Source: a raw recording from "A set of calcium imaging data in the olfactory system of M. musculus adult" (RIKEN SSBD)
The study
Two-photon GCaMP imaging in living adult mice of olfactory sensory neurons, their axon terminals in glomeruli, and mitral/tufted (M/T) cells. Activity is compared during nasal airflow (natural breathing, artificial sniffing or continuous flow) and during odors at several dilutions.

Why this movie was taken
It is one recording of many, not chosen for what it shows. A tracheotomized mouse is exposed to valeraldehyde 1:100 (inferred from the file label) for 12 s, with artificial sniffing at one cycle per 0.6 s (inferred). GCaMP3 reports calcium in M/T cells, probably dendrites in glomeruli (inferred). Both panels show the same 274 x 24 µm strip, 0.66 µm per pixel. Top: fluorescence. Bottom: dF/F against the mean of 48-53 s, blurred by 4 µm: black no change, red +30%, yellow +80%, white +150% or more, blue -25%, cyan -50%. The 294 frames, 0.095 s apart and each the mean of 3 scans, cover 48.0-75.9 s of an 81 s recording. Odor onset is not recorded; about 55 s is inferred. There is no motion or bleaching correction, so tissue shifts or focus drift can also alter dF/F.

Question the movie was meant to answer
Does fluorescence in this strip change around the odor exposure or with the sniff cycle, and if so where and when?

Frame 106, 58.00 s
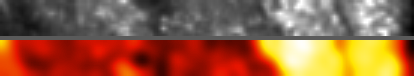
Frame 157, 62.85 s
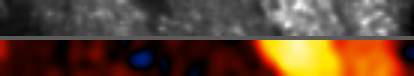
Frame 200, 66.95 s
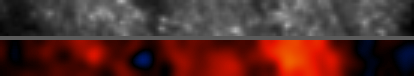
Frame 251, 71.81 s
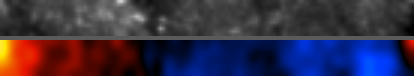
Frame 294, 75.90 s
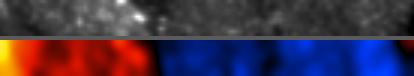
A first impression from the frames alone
Offset-type rebound in the dim edge: excited first, adapted to near baseline, then excited again when odor drive ends. Seen: the dim edge is among the first regions to rise (54.76 s) and exceeds +100% by 55.8 s. It falls to near baseline by about 66-67 s, while the inner neuropil is still responding. By 67.90 s, under 1 s after the flank collapses, it is strongly raised again and stays at about +45-85% to the end. The bright-puncta neuropil also switches from near baseline to about +30% peaks. Falling calcium during odor and rising calcium after it is more than simple adaptation and recovery, because the level overshoots the pre-odor baseline for 8 s. Inference: release from feedforward or lateral inhibition, rebound firing of M/T or tufted cells, or receptor neurons whose airflow response is suppressed by odor and rebounds. A step in depth at odor offset is the main rival, since the edge has low baseline fluorescence.

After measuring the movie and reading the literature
Smell patch falls silent, revives after odor ends
In four of four recordings of one field of a mouse's olfactory bulb, a patch responds early to a strong odor, falls almost silent while the odor response continues nearby, then becomes active again for at least 8 seconds after the nearby response collapses, pulsing with the artificial sniffs.

Untested first: no movie with another dose, duration or blank, no odor trace, no receptor-axon recording and no reference dye was available. The cause therefore stays inferred. What is counted is one patch in one field, in 4 of 4 recordings.

A glomerulus is where one receptor type hands its signal to the bulb's output cells. The left end of this strip is dark at rest and is probably the margin of a separate glomerulus. When odor arrives it crosses threshold 0.09-0.28 s before the inner neuropil in 4/4. It does not clearly beat the flank in 2/4 when a fraction of peak is used. It then fades while its neighbours still respond: 4-9 % of its peak rise remains late in the odor. As the inner neuropil collapses at 67.15-67.43 s, the patch returns, within about 0.1-0.3 s in three trials and up to 0.8 s in _4. It climbs over 5-8 s to 54-63 % of its first peak. The first reader's observation stands, corrected to 'near' baseline and to a ramp.

The return is hard to explain as an artefact. The patch pulses at the sniff rate at 16-29 times noise after odor, against 0.7-2.3 before, 4/4. Dim control areas do not follow. Drift is small and mostly earlier. Against this, image similarity drops a little at offset, and dot contrast rises in _3 and _4 and slightly in _5; in _1 it does not, and the patch still returns. Averaging three scans and light smoothing could blur timing by a frame but not make this course. Puncta show only a weak version.

For cause I favour, at about 45 %, a sensitive glomerulus silenced by strong odor and re-recruited as concentration falls. The deepest fade, the sniff-locked return in a patch with little clean-air response, and reported high-dose suppression of sensitive output glomeruli support it. Against it, _1 and _3 show little decline by the end. Release from inhibition is close behind at about 35 %; neighbours drop below baseline, and the nearest opened paper proposes it for OFF responses. Mostly reduced clean-air pulsing in the neighbours (inner neuropil is unchanged in _5) and a slow ramp speak against simple unmasking or brief rebound firing.

That paper, PMC13066794, describes nearly exclusive ON and OFF groups in mouse output glomeruli. Left as new is one patch doing both, with near-silence between and sniff-locking after. The odor-afterimage paper and the source paper could not be read, so either may already show it. I score it as a robust new case of a known kind.

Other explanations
1. Circuit after-response: release from inhibition unmasks input (first reader's idea). About 35 %. For: return is close to the neighbours' collapse, neighbours go below baseline, and PMC13066794 proposes released inhibition for mouse OFF responses. Against: clean-air pulsing of flank (4/4) and inner neuropil (3/4) is reduced, not unmasked; edge and flank after-odor courses show no consistent opposition (r=0.75, 0.65, 0.08, -0.92). A multi-second ramp is long for rebound spiking (inference).

2. Receptor neurons whose clean-air response rebounds. About 8 %. For: sniff-locked. Against: almost no clean-air pulsing in this patch before odor.

3. Two overlapping sources, one ON and one OFF. About 6 %. Against: maps match, high-pass r=0.68-0.88 in 4/4. Only about 10-20 um is in view, so not excluded.

4. Depth or lateral shift. About 6 %. For: dot contrast rises at offset in _3 and _4, slightly in _5, and image correlation drops. Against: the edge returns in _1 with unchanged dot contrast, dim control areas do not follow, new 1.66 Hz pulsing is not shared by the flank, and the rise is a multi-second ramp. No reference dye.

5. Plain adaptation and recovery. Not sufficient: the level ends far above pre-odor in 4/4.

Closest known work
NEAREST OPENED: PMC13066794 (iScience 2026). Same: OFF responses in mouse M/T glomerular dendrites, lasting long after odor; released inhibition proposed. Differs: awake mice, 5 s odors, other odorants, ON and OFF groups nearly mutually exclusive. Left as new: one patch with early ON, near-silence, then a sniff-locked OFF phase.

Others:
- PMC11908152 (opened). Same: sensitive M/T glomeruli respond less at high dose. Differs: in passages read, no return as dose falls.
- PMC3578271 (opened). Same: OFF cells, tied to odor end by varying duration. Differs: juxtaglomerular cells, 2 s pulses.
- PMC6397952 (opened). Same: M/T cells preferring concentration decrements. Differs: single units, brief steps.
- PMC8059884 (opened). Same: adapting and suppressive input dynamics. Differs: no such return in passages read.
- PMC4585128 (opened). Same: habituation after prolonged odor, placed in receptor neurons; cites Lecoq 2009 (not opened). Differs: no return in passages read.
- PMC8127944 (opened). It cites rebound excitation of tufted cells after inhibition.
- PMC5517565, PMC4672005, PMC5719977 (opened): no match in passages read.
- PMC3761593 (Patterson 2013, odor afterimage): tried, not in the open collection; likely close and unchecked.

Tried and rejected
- Repeated frames, clipping, drift and focus: they do not explain the edge. A small focus change in 2-3 trials is possible.
- Averaging: frames are means of 3 scans (0.095 s) and the gray panel is lightly smoothed. This limits latency to about one frame and softens edges, but cannot create a multi-second ramp or 1.66 Hz pulsing (inference). Gamma and offset distort percentages only. The excerpt ends at 75.9 s, so the end of the return is not seen.
- Edge as strictly the first region: not supported against the flank in 2/4 at 30 % of peak.
- Mutual inhibition of edge and flank after odor: inconsistent sign.
- Shortening over trials: end/peak 1.00, 0.88, 0.74, 0.51 for _1, _3, _4, _5. n=4, trial order assumed; a lead only.
- Puncta rebound as a separate finding: too weak.

